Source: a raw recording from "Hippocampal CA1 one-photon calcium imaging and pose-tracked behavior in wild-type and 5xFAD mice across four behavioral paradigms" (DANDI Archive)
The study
The authors recorded dorsal CA1 in freely moving mice during open-field and contextual fear tasks; in some tasks, wild-type and 5xFAD mice received saline or the NMDA-receptor blocker MK-801.

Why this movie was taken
It is one of 201 sessions, collected for asking how CA1 cells represent place, movement, objects and context; this clip was not chosen for its content. Wild-type male F34, 13 months old, is in a round 98 cm open field on day 2 of 3, about 6 min after MK-801 (0.3 mg/kg i.p.). GCaMP6s (AAV, CAG promoter) brightens as calcium rises; imaging is through a GRIN lens. Left: fluorescence, fixed contrast. Right: local rise above each pixel's 30th percentile, diffuse background removed, black 0 to white +30%; field-wide changes show only on the left. Clip 0-59.43 s, 178 frames, about 0.34 s apart, each averaging 10 raw frames, so faster changes are blurred. 2.53 µm per pixel; motion-corrected by the authors, lossy compression, bleaching not corrected. The mouse is not shown; behaviour scoring: running peaks near 6-8 and 18-20 s, motionless 21.6-41.5 and 42.0-53.0 s, moving again afterwards, rearing 58.3-59.4 s; by the wall until 57.7 s, then middle zone.

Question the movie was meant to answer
Where and when does CA1 calcium change in this MK-801-treated mouse, and does it vary with movement, immobility or position?

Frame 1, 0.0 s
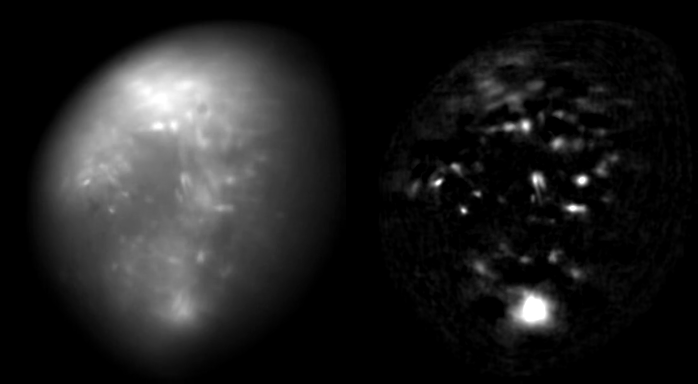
Dorsal CA1 is a thin sheet of pyramidal cells, with interneurons among and around them, that receives excitation from CA3 and entorhinal cortex. When a pyramidal cell fires, voltage-gated channels admit calcium, which GCaMP6s reports as a brightening that fades over a second or more. NMDA receptors add calcium at synapses and support dendritic plateau potentials and bursts. MK-801 blocks their open channels, and about 6 min after injection it is probably still building up: in other mice given a lower i.p. dose, brain levels were highest at 30 min [PMC6806415]. The CAG promoter is not neuron-specific, so glia may also carry the sensor. The test is whether calcium follows running, the long immobility or the late departure from the wall.

At the start, activity is sparse and scattered: a couple of dozen compact sources stand above their own low baselines while most of the field is quiet. Several are soma-like spots; others are elongated or paired streaks, probably neurites or cells seen obliquely. The strongest source, at one end of the field, is about 60 µm across at half its height, with a halo beyond 100 µm, too broad for one focused soma; it could be a deep, blurred cell, several co-active cells or an astrocyte territory. The brightest resting tissue is not the most active, so its glow probably reflects expression and out-of-focus fluorescence. One frame cannot show whether these signals are rising or decaying.

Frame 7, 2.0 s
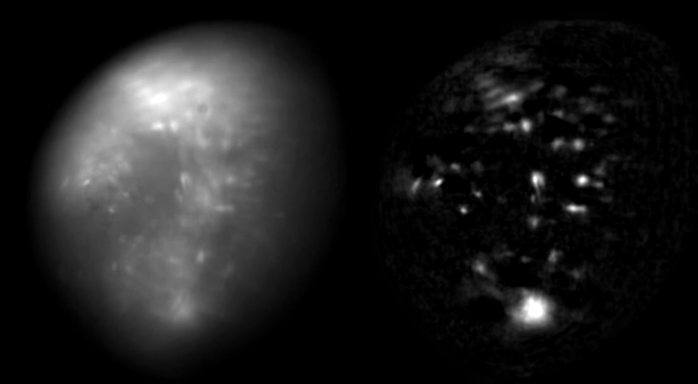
A few cells begin new calcium transients while others decay, so active cells turn over one by one. Below the paired streak near the centre, an almost silent spot brightens within about 0.7 s, then dims slightly by 2.0 s. That fast rise and slower fall fits a brief burst of spikes followed by calcium clearance and slow GCaMP6s unbinding. One member of the pair above strengthens between 1.7 and 2.0 s and holds, and elongated sources in the brightest tissue and at the near edge, opposite the far side, also strengthen. Meanwhile several small spots fade gradually, probably from firing that ended before the clip began. Field-wide fluorescence sinks too, by about 7%, while the mouse is barely moving, perhaps as diffuse neuropil calcium falls.

The broad source is already decaying: its local rise in raw fluorescence drops by about a quarter in these 2 s, which the saturated display hides. A faint band toward a neighbouring spot strengthens around 1 s, then weakens. Its loss is slow for a single GCaMP6s transient, which suggests some continued firing or slow glial calcium, though blurred overlapping cells remain possible. MK-801 has not abolished these transients, which is expected because AMPA-receptor input and voltage-gated channels can still drive them. Running has not yet peaked, so no link to movement can be drawn.

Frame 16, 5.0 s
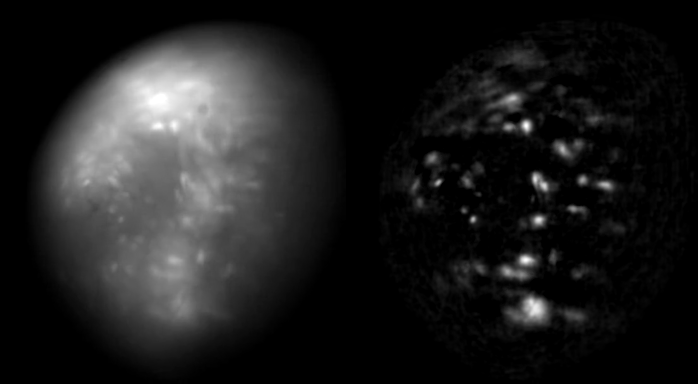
A cluster of cells fires within about a second, replacing the one-by-one turnover seen earlier. The cell below the paired streaks leads, brightening again between 3.4 and 4.0 s. By 4.7 s, two or three sources near the broad one have risen from near baseline, along with a pair toward the bright tissue, an elongated source at the far side and a small spot beside a fading neighbour. At 5.0 s another appears against the paired streaks. Older transients keep decaying, so individual cells are recruited selectively. At the same time field-wide fluorescence turns upward, gaining about 7% between 3.0 and 5.0 s even between the cells, probably from neuropil and out-of-focus activity, though blood flow or focus could contribute.

Such near-synchrony suggests shared excitation, probably from CA3 or entorhinal cortex, or brief release from inhibition. The mouse is already moving at 6-7 cm/s and heading for its 6-8 s running peak, so locomotor drive is plausible, but one coincidence cannot separate it from place input or a brief population burst.

The broad source keeps losing signal, with about half of its starting rise left at 5.0 s, while streaks emerge inside it and its flank brightens, favouring overlapping cells or processes over one uniform source.

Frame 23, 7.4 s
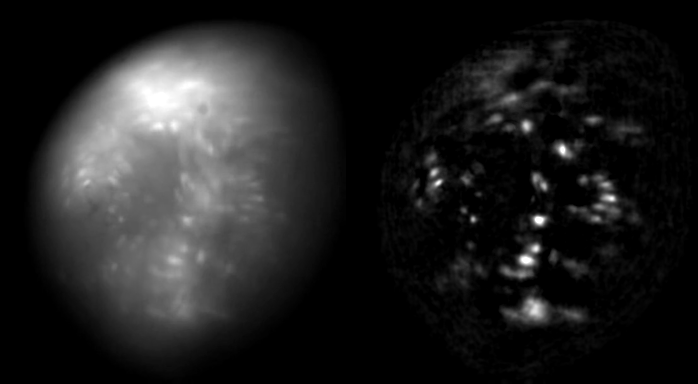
As the mouse reaches its running peak, CA1 recruits neighbouring cells in steps. On the far side, the elongated source that rose in the last cluster is joined by a second beside it at 5.7-6.0 s, a third by 6.7 s and at least one more by 7.4 s, forming an arc of parallel streaks. Their staggered onsets suggest several cells rather than one, and off-axis lens blur may stretch round somata into streaks. The cell below the paired streaks re-fires between 6.0 and 6.7 s, a new spot rises against a bright neighbour near the broad source, and cells at the opposite edge strengthen by 7.4 s. The paired streaks and the broad source decline.

Recruitment spread over two seconds fits changing place- or speed-related input better than a single sharp-wave ripple, which lasts about a tenth of a second. Running appears at two levels: new cell onsets are several times as frequent as in the first 4 s and field-wide fluorescence keeps climbing, while some individual cells fall as others rise. The broad climb probably reflects summed neuropil and blurred cells, though blood flow or focus could contribute. Residual tissue movement would not readily explain the cell-by-cell timing.

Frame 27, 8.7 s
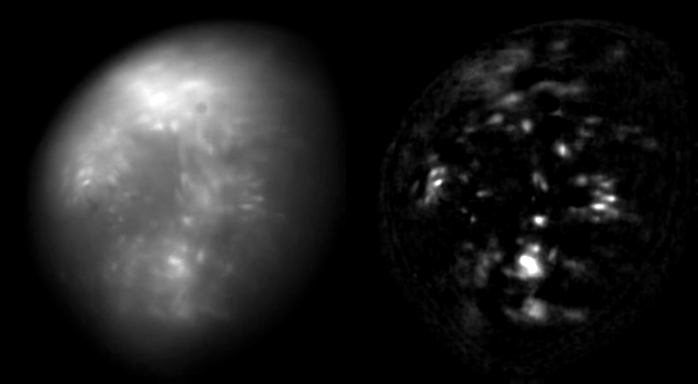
Just after the running peak, calcium climbs strongly in one small group of CA1 cells while many of their neighbours decay. The bright soma-like source above the broad one builds from 7.7 to 8.7 s, and signal beside it, toward the broad source, rises about a second later, from 8.1 s. That lag points to a second, overlapping cell joining the first, although blur could also widen one very active cell. A rise lasting about a second suggests repeated spikes whose GCaMP6s signals sum, so strong firing persists despite early MK-801 exposure.

On the far side, activity passes between neighbours: a lower streak brightens sharply by 8.1 s as the upper ones weaken, supporting separate cells. The opposite edge also recruits added streaks, while the paired streaks, the cell below them and the broad source fade. A faint, diffuse rise beside the leading group could be neuropil or out-of-focus cells.

Field-wide fluorescence peaks at about 8.1-8.4 s, some 16% above its low at 3.0 s, then turns down as the mouse slows. Summed input or neuropil calcium that follows running is a likely source, with GCaMP6s adding lag. The cell-level turnover could follow changing position or slowing, but one passage cannot distinguish them.

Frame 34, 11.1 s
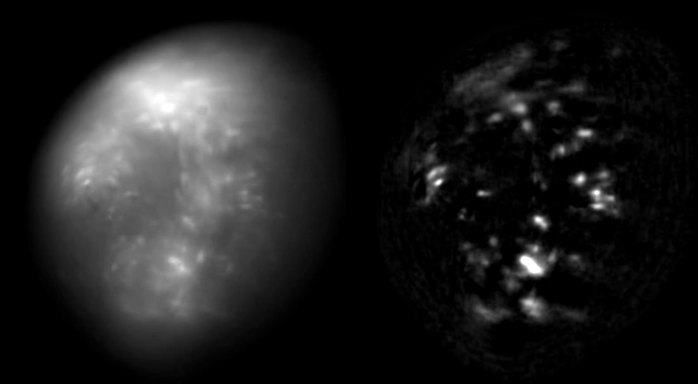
Between the two running peaks, CA1 recruits another local set of cells, then falls mostly into slow decay. By 9.1-9.4 s, a compact cell on the inner edge of the far-side streak group brightens sharply, and two sources light up beside an already active cell toward the bright tissue, forming a short row. The older cell in that row fades as its outer neighbour peaks, so firing again shifts between adjacent cells. The near-coincident onsets in these two patches suggest shared input, although place drive and a brief population burst remain possible.

The leading group settles into a two-lobed shape, and its lobes part in time: in raw fluorescence the first lobe peaks at 8.7 s and declines while the second keeps climbing to overtake it, strong evidence for a second, overlapping cell. A compact source toward the field's centre gains a similar flank by 9.4 s. Weaker, diffuse patches rise nearby and beside the broad source, probably from neuropil, deep cells or glia. Field-wide fluorescence meanwhile falls by about 6% as the mouse slows to a near standstill.

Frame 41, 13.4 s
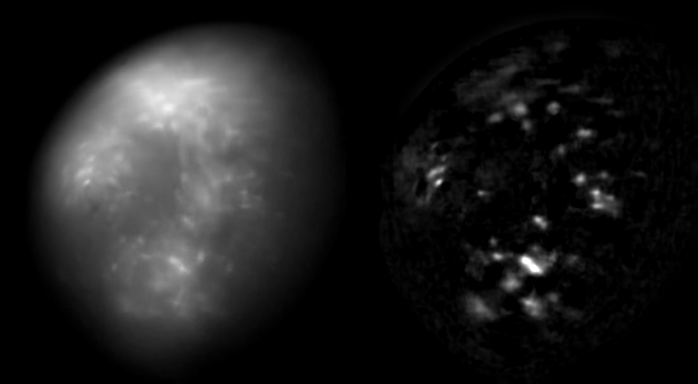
CA1 shifts from recruitment into decay between the two running peaks, with new calcium confined mainly to one neighbourhood. Beside the two-lobed leading group, a compact spot emerges by 11.8 s, is clear by 12.1 s and then holds, probably a cell that fired a short burst. A softer source between the leading group and the broad one strengthens over the same second or so, and a diffuse patch near the broad source becomes rounder and brighter by 13.4 s. Their blurred outlines and slower build-up suggest deeper cells, neuropil or glia.

Elsewhere, the paired streaks, the short row toward the bright tissue, the far-side group and the flanked central source fade gradually, as expected when spiking slows and GCaMP6s releases calcium. The leading group joins them: raw fluorescence shows its second lobe holding until about 12 s, then both lobes falling, although the display still looks nearly saturated. The diffuse glow dims across the whole field, not just in the brightest tissue, by about 6% from 11.1 s. With the mouse nearly still, less running-related input and less neuropil calcium could explain this quieting, but local recruitment continues without a running peak.

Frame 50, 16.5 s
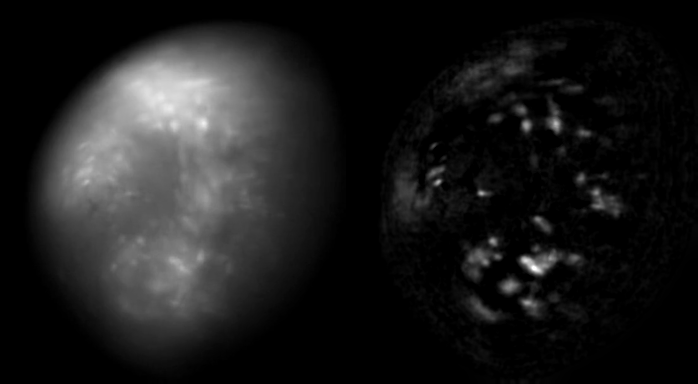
Before the second running peak, CA1 resumes recruitment, one cell after another, beside the bright tissue. A cell there that has been fading since the start of the clip fires again between 14.8 and 15.1 s, while older neighbours keep fading. A compact neighbour, silent until now, then brightens sharply between 15.4 and 16.1 s and holds. A thin extension toward the bright tissue appears with it, perhaps an obliquely viewed dendrite or an overlapping cell. Their onsets are about a second apart, which favours changing input to individual cells over one brief population burst. Place input or pre-run drive could explain this, but position along the wall is not shown.

Beside the leading group, a soft patch builds from 14.1 s into a lumpy cluster, probably several blurred cells plus neuropil. Both lobes of the leading group dim in parallel, while a source on their flank strengthens near 16 s, so it is probably another cell. A small central source also rises by 14.8 s. Field-wide fluorescence bottoms out near 14.8 s and starts to recover. The near edge's slow, diffuse rise is probably neuropil, deep cells or glia, though a slight focus shift remains possible.

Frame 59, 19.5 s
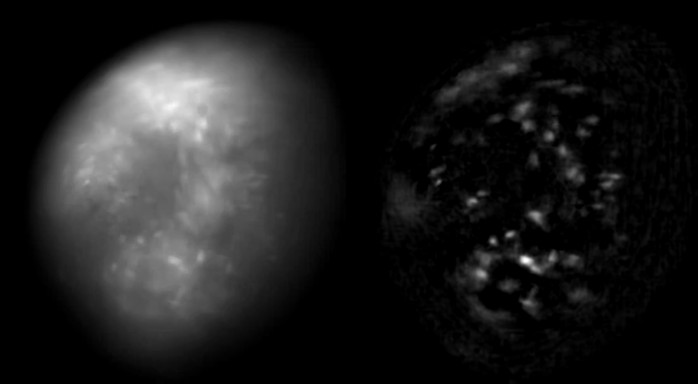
CA1 recruits two sets of cells in succession as running reaches its second peak. Between 16.8 and 17.5 s, one cell brightens beside the small central source and another just beyond the leading group. Both are strongest near 18.1-18.5 s and fading by 19.5 s, which suggests brief bursts. A source also rises near the far side, while the compact cell beside the bright tissue decays.

Between 18.8 and 19.5 s, during the run, several cells light up in a chain from the bright tissue toward the far side, the flanked central source strengthens again, and a compact spot emerges within the soft cluster. Shared locomotor or place-related excitation could recruit this second set, though a brief population burst remains possible. Running-related tissue movement may contribute, but many older sources hold their positions.

In the leading group, the strongest signal passes from one lobe to the other, further evidence for separate cells. Field-wide fluorescence rises again, by about 7% since 14.8 s, roughly half the rise at the first peak, so a broad running-related increase repeats while individual cells both gain and lose. The area of brightly active cells is nevertheless smaller than at the first peak, so similar speed does not bring the same amount of cellular activity.

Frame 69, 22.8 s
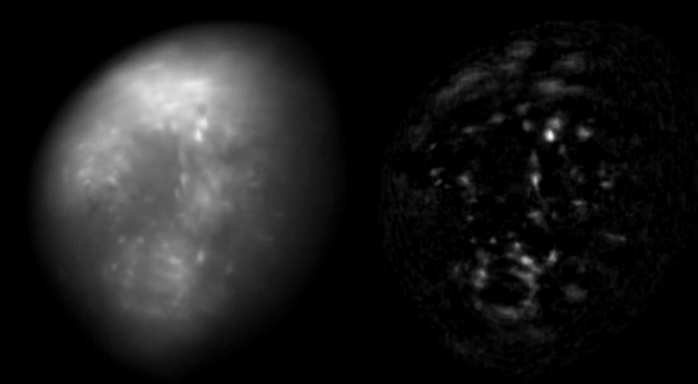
As the mouse slows and then stops at 21.6 s, CA1 activity narrows to fewer cells but does not shut off. One member of the chain beside the bright tissue fires strongly between 19.5 and 20.1 s, then stays bright beyond the stop, while the rest of the chain, the flanked central source and the leading group fade. Sustained brightness suggests continued spiking, although slow GCaMP6s decay adds to it.

On the inner side of the chain, a spindle-shaped source brightens from 20.5 to 21.2 s and then dims slowly. It lies where the inner member of the early paired streaks was, with a closely similar outline, so the same cell has probably fired again. A thin process trails from it toward the flanked source, so this is probably a neuron with its soma and a dendrite near focus; the shape alone cannot tell pyramidal cell from interneuron.

By 22.2-22.8 s, during stillness, neighbours of the persistent cell rise and diffuse patches strengthen in the bright tissue. New recruitment therefore does not require running. Field-wide fluorescence nevertheless starts to fall after about 20.8 s as the mouse slows, most visibly at the near edge, probably reflecting less neuropil calcium, though a focus shift could contribute.

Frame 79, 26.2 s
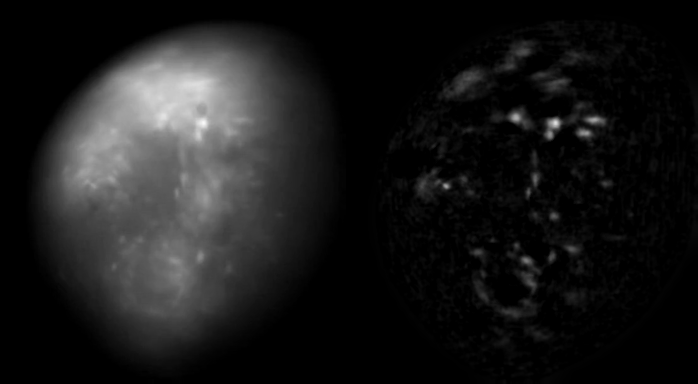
CA1 keeps recruiting cells during the immobility, mostly as neighbours along the edge of the bright tissue. On the far side of the persistent cell one elongated source rises between 22.8 and 23.5 s, and a second beside it starts slightly later and climbs until about 25 s; both then dim only slowly. By 24.5 s the persistent cell is fading as its upper neighbour overtakes it, another handover between adjacent cells. A third group brightens on the inner side by 25.2 s and holds.

Also by 25.2 s, a compact cell lights up at the near edge within a soft patch that spreads by 26.2 s, probably neuropil or blurred cells. This renewed activity weakens any link between that edge's calcium and running, though a slight focus shift could contribute. The spindle-shaped neuron and many sources at the end near the broad source fade, and field-wide fluorescence sinks by another 6%, so the general level falls even while local recruitment goes on.

Since the mouse is still, changing position cannot drive this turnover. Recruitment over about two seconds does not fit one sharp-wave ripple; repeated ripples, a stationary place signal, as CA1 place cells can carry during immobility [PMC13400744], or other internal input remain possible, and MK-801's contribution cannot be isolated.

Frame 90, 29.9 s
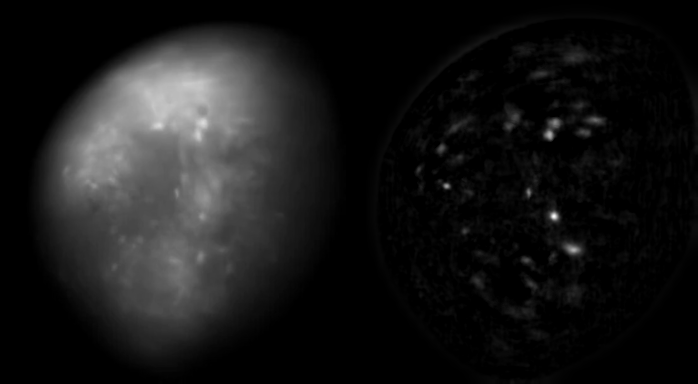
During continued immobility, CA1 recruits scattered cells close together in time, then some refire. Between 27.5 and 28.5 s, the previously persistent cell beside the bright tissue brightens again and overtakes its upper neighbour, reversing their handover. Over the same second, a blurred, lobed source replaces the fading compact one on the inner side, small spots appear toward the near edge, and an elongated source below the small central cell rises and then holds. The widely separated sites and sharing of one brief window suggest common excitation. A sharp-wave ripple is a candidate, since ripples are common in immobile rodents, but there is no electrical recording and averaging blurs the onsets.

Individual timing persists too: the central cell brightens by about 27 s, dips, then peaks again at 29.9 s, while the compact near-edge cell recovers at 29.2 s. Its surrounding soft patch has faded, so cell and patch are probably separate signals. Diffuse signal declines across the whole field, which by about 30 s has settled roughly 14% below its level during the last run. With the mouse motionless, lower neuropil and deep-cell calcium could explain this, though bleaching or slight focus drift could contribute.

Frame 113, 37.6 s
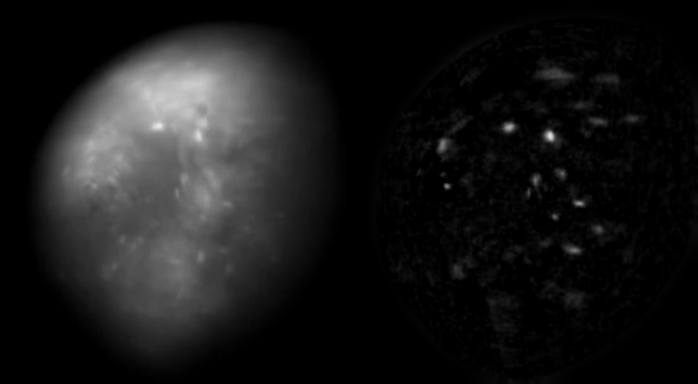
During the continued stillness, CA1 shifts its activity toward the centre of the field, one cell after another, and then reactivates cells beside the bright tissue. A cell near the elongated lower source appears by 31.2 s. By 32.6 s a compact cell at the inner edge of the bright tissue fires strongly, while an elongated central source builds toward its peak at about 33.6 s. By 34.9 s a tapered soma with a thin process lights up, probably the earlier spindle-shaped neuron. Soma and process then fade together, as expected if spikes carry calcium into a dendrite. A second soma appears over the same interval, joined to the elongated source by a faint band that could be a dendrite or blurred cells.

By 37.6 s the previously persistent cell refires without its upper neighbour and the inner-edge cell recovers, possibly through shared input, while the small central cell decays. Such staggered firing needs neither running nor changing position; repeated internally generated events are plausible, and MK-801 has not silenced these cells.

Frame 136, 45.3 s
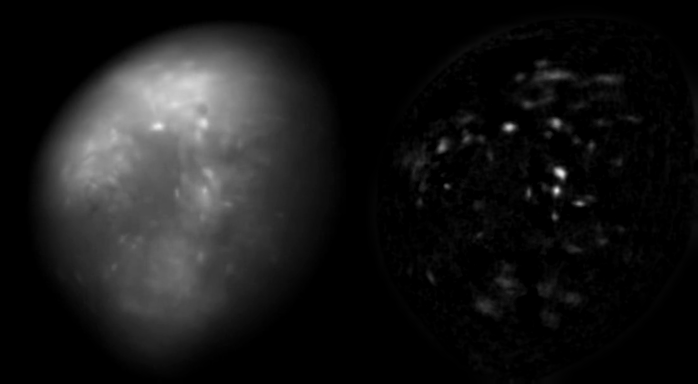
During continued immobility, CA1 produces its strongest central activity since the mouse stopped, and cells are recruited more than twice as often as in the preceding 8 s. By 38.9 s the second soma fires to near saturation while the elongated source it adjoins brightens again, and the band between them is clearer. This repeated co-activation suggests a soma with its dendrite or two cells sharing input, though blur prevents a choice. A compact cell just below appears by 40.3 s and fires strongly, about a second after its neighbour. Both cells fade only slowly through 45.3 s, which suggests repeated spiking followed by slow GCaMP6s decay.

Elsewhere, the inner-edge cell refires by 41.6 s, several spots strengthen toward the near edge, and by 42.3 s the upper neighbour fires again and overtakes the previously persistent cell. That event spans the brief break in stillness at 41.5-42.0 s, but the central burst precedes it and so does not need movement. The small central cell recovers by 44.0 s. Field-wide fluorescence stays near its low level, so this is a local burst rather than the broad rise seen with running. Repeated use of the same cells fits internally generated reactivation or a stationary place signal, both still possible under MK-801.

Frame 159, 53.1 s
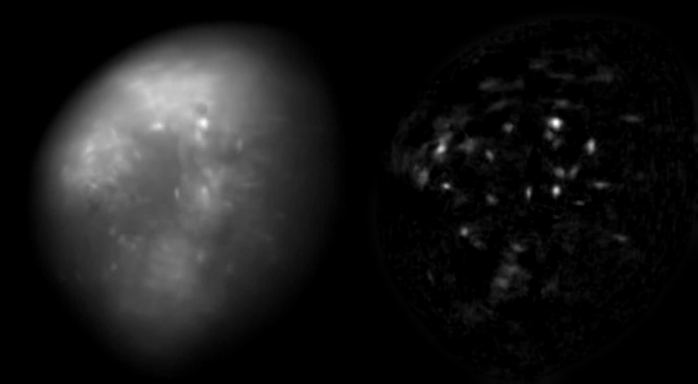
CA1 keeps rotating activity among a recurring set of cells to the end of the immobility. Beside the bright tissue, a third cell, about 25 µm from the previously persistent one, fires by 46.7 s as the upper neighbour dims. By 51.7 s the upper neighbour itself fires to near saturation, overtaking both. In the centre, the second soma fades steadily while the compact cell below it refires at 49.7 s, so these are separate cells that can share a burst without staying coupled.

Other cells join at different times: a far-side source by 48.0 s, a cell toward the broad source that peaks near 49.0 s and decays, and the small near-edge cell again by 49.0 s. Several weaker spots appear by 51.7 s, just before movement resumes at 53.0 s. Field-wide fluorescence reaches its lowest point near 50 s and then climbs about 5% by 53.1 s, most of it before the scored movement. Like the upper neighbour's burst, this lead fits arousal before moving or small movements the scoring missed. Diffuse near-edge signal rises too, but a faint arc along the tissue suggests a small tissue or focus shift contributes.

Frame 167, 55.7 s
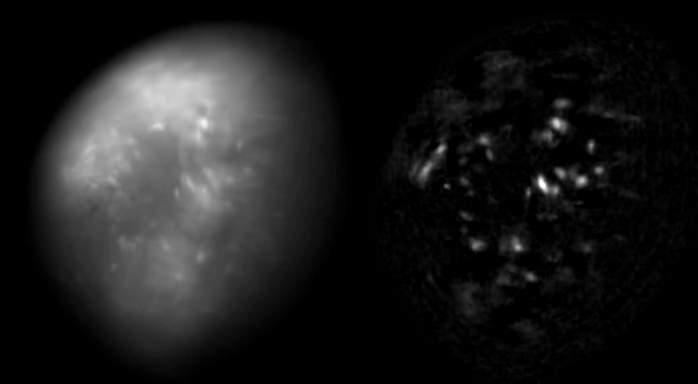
CA1 recruits a new set of cells within about a second of the mouse moving again, beginning in the centre. Between 53.4 and 54.1 s, an elongated source beside the compact central cell jumps to near saturation and a neighbour above it brightens. The elongated source lies where the outer member of the paired streaks fired at 5.0 s, as the mouse built up to its first run, so one cell may have joined both starts. It stays bright through 55.7 s, consistent with a strong burst, possibly repeated spikes, plus slow GCaMP6s decay. By 54.4 s a cell toward the broad source rises from a soft patch, with another spot at that patch's edge. A lower compact source and a near-edge streak follow by 55.4 s, then cells on the far side of the centre by 55.7 s.

This outward sequence over two seconds fits changing locomotor, arousal or place input better than one ripple. The cell that was brightest beside the bright tissue dims, so moving again reshuffles the active set. Field-wide fluorescence also rises, by about 8% since 53.1 s, as in the earlier runs, which rules out bleaching as the whole cause of the low level during stillness. Neuropil is a likely source, although movement-related focus shift could contribute, including to the near-edge streak.

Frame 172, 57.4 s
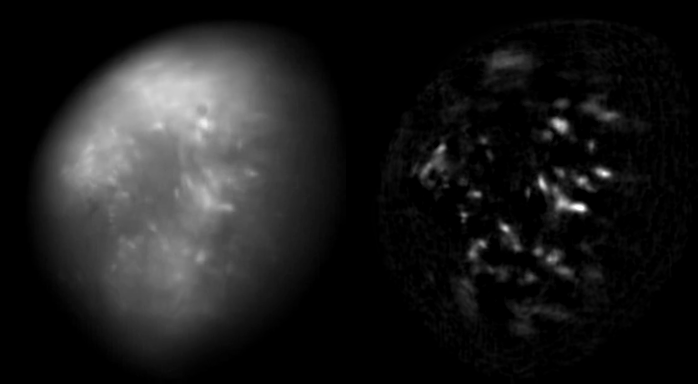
CA1 brings in a second wave of cells while the mouse is moving but still by the wall, about a second before it leaves. Just below the elongated central source, a forked signal appears by 56.7 s and its outer arm nears saturation by 57.4 s, as the elongated source and a compact neighbour fade. The fork is also clear in raw fluorescence. Its arms brighten unequally, so it is probably several overlapping cells, though a soma with dendrites is possible. The outer arm sits about 10 µm from the source that fired with the second soma at 33.6 and 38.9 s and has a different outline, so it is probably a separate neighbour. A build-up over about 0.7 s suggests repeated spikes whose GCaMP6s signals sum. A cell on the far side of the centre also strengthens by 57.4 s.

Toward the broad source, activity passes from the soft patch to a sharper neighbour, and further spots join by 57.4 s. Movement or approach to a new place could drive this, and field-wide fluorescence keeps climbing. Near-edge streaks and lower sources change shape as well as brightness, so some focus shift probably contributes there.

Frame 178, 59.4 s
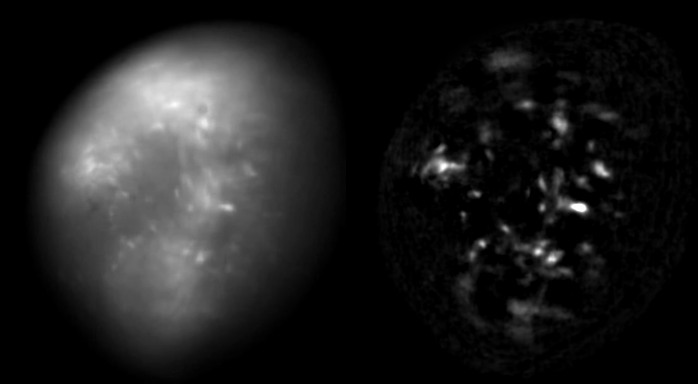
CA1 switches in another set of cells as the mouse leaves the wall at 57.7 s and starts rearing at 58.3 s. The fork's outer arm grows until 58.4 s and holds near saturation while its inner arm dims, strengthening the case for separate cells. A straight streak appears above the fork by 58.1 s, perhaps a dendrite or an obliquely viewed neighbour. At the near edge, a streak with a branched outline rises from 58.1 to 58.4 s, holds and shows in raw fluorescence. Toward the broad source, a pair strengthens until about 58.8 s, then eases.

Input tied to the new position or the rear could drive this, but the outer arm was already firing by the wall. The streaks' abrupt appearance and reshaping of a far-side source allow some focus shift. Field-wide fluorescence tops out at 58.4 s, about 22% above its low near 50 s. Across the clip this broad signal rose around each bout of movement and sank during stillness, and new cell onsets were commonest around the first run and after movement resumed, with one burst during stillness. Which cells took part differed each time; one pass cannot establish place coding or isolate MK-801's effect.

